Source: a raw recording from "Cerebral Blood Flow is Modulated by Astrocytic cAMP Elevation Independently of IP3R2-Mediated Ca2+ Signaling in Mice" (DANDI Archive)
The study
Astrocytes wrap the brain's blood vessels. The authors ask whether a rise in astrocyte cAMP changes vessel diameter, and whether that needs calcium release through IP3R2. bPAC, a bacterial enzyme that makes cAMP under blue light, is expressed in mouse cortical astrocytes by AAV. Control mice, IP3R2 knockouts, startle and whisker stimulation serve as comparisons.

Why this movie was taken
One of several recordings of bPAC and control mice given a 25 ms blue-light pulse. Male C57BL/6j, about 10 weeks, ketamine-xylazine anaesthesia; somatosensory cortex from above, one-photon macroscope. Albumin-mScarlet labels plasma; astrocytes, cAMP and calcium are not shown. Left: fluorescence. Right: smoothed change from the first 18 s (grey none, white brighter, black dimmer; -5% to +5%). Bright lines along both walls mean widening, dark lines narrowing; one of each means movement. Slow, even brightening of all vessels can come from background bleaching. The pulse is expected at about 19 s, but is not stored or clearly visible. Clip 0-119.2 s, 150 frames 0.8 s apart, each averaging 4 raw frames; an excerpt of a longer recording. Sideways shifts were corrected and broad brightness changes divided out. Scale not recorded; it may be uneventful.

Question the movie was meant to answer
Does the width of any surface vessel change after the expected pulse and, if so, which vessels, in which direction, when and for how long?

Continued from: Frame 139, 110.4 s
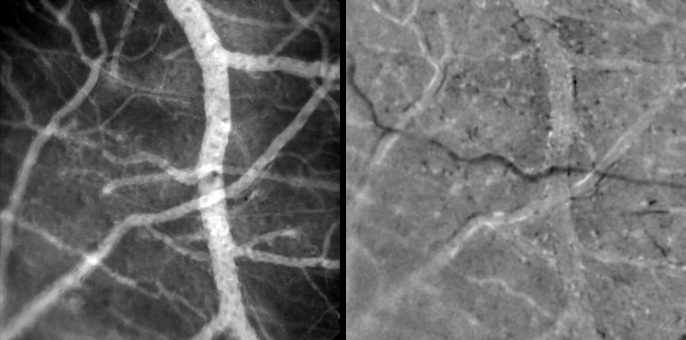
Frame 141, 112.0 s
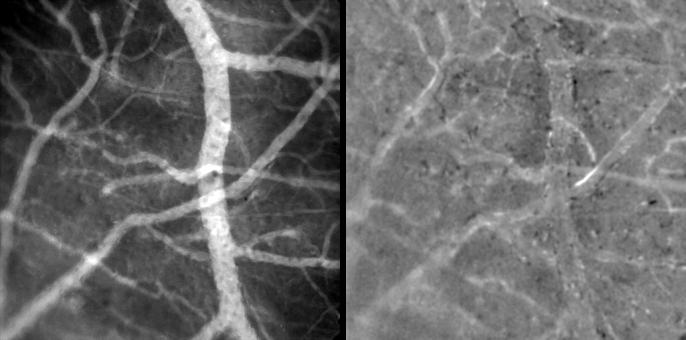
Both presumed arteries widen together in the clearest arterial event so far. Between 110.4 and 112.0 s the left one goes from about 1% below baseline to about 2% above it, and the diagonal one from about 1% to about 2% above; the diagonal is widest just beyond its trunk crossing, at 5-6%. The trunk stays at baseline. A rise shared by two separate arteries but not the vein can't be sideways movement or bleaching, so it is probably vasomotion or a brief pressure swing. The diagonal's upper wall line is at its brightest because that wall moves outward while the opposite one hardly moves. About 93 s after the expected pulse, with similar smaller swings before it, this isn't evidence of a light response.

The winding venule flushes its red-cell-rich stretch and refills with mildly plasma-rich blood. At 111.2 s the upstream stem has cleared while darkness remains from the trunk to the far edge; by 112.0 s most of its course is faintly bright, as left-to-right flow predicts. The fine tributary turns plasma-rich from its upstream end at 111.2 s, and by 112.0 s the signal is strong almost to the junction. Small vessels beside the venule's far segment, and others near the top, also brighten by 112.0 s.

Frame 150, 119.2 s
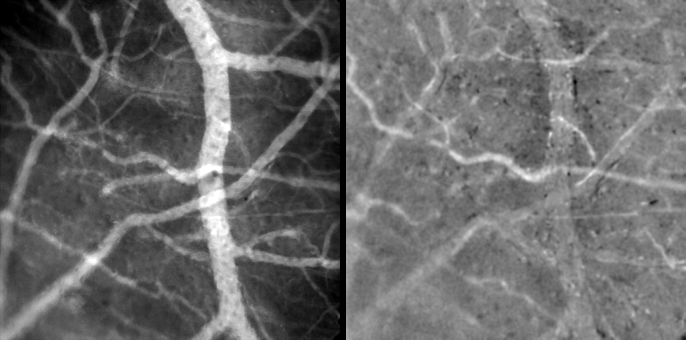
The presumed arteries relax from their shared widening. The diagonal one stays about 2% above baseline to 113.6 s and settles near 1% from 115.2 s; the left one returns to baseline by 115.2 s. The bright stretches on the diagonal's upper wall at 113.6-114.4 s mark where it is widest, up to about 4%, and fade by 116.8 s as it narrows. The dark line along its lower wall at 118.4-119.2 s is probably displacement. The faint fill in both arteries and the trunk fits bleaching.

The winding venule again changes content. A thin red-cell-rich core reaches the far edge at 113.6 s, plasma-rich blood replaces it by 115.2 s, and another strong plasma-rich stretch moves from its far-left feeder to the trunk at 118.4 s and the far edge at 119.2 s. The looped top vessel and fine tributary brighten alongside it, suggesting shared upstream fluctuations.

Through about 100 s after the expected pulse, the arteries show brief swings of 1-2%, but no sustained change beyond about 1% and none timed to the pulse. The mouse is listed as carrying bPAC, so the possibilities are a response too small or too deep to see here, weak expression under this view, or a missed pulse.

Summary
Plasma labelled with albumin-mScarlet shows the lumens of pial vessels over somatosensory cortex in a mouse listed as carrying bPAC in its astrocytes; neither cAMP nor astrocytes are visible. A probable vein forms the trunk, and two probable arteries lie to its left and diagonally across it. The two arteries widen and narrow together by about 1-2% while the trunk does not follow, which supports calling them arteries and fits vasomotion or shared pressure swings. These swings begin before the expected pulse (4.0-4.8 s) and recur irregularly (largest near 72 and 112 s). Slight displacement and bleaching add one-sided wall lines and a faint fill. Blood content changes most: a winding venule passes alternating plasma-rich and red-cell-rich stretches left to right (dark at 56.0 s, bright at 119.2 s). One fine tributary stalls: its pattern is fixed until about 15 s, flows, is held again from about 44 s to 61.6 s with one jerk at 49.6 s, and is released at 62.4 s.

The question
The movie answers in part. No surface vessel shows a sustained width change locked to the expected pulse: in the first 30 s after it both arteries stay within about 1.5% of baseline, and the trunk within about 1% throughout. The only clear width changes are brief. At 25.6-27.2 s the left artery widens by about 1%, hardly more than before the pulse. At 71-72 s it widens by about 2% and the diagonal by 1%. At 111-114 s both widen by about 2%, the diagonal by 5-6% just beyond its trunk crossing, and the left one is back by 115.2 s. The diagonal averages about 1% above baseline at the end, and the trunk's upper side branch drifts about 1.5% narrower; drifts this small can come from bleaching, and vessels in a control recording drift by about 1% too. A deeper response, or one below about 1%, remains possible. Without a pulse record or visible cAMP, the result cannot test cAMP's effect.

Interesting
First, the tributary's stall. Its contents stay put for about 18 s while the venule it drains into keeps flowing, then clear within a second or two. In awake mouse cortex most stalls last under 8 s [PMC10495839], and even brief ones lower capillary oxygen [PMC12340613]. I am confident of the arrest, unsure of the cause; labelling leukocytes and red cells would show what lodged.

Second, the winding vessel collects several feeders and the tributary yet crosses the trunk without visibly draining into it. I have called it a collecting venule, but it could be a dural vessel above the pia, outside the reach of cortical astrocytes. I am unsure; two-photon depth imaging, with dura and smooth-muscle markers, would decide.

Third, the arteries' shared swings. Slow oscillations (0.06-0.2 Hz) are known in cerebral arteries of anaesthetised mice and may follow neural activity [PMC12285523]. Here they set the floor that any cAMP response must exceed. I am fairly confident they are shared, less so of the cause; record arterial pressure and respiration, and average many pulses.

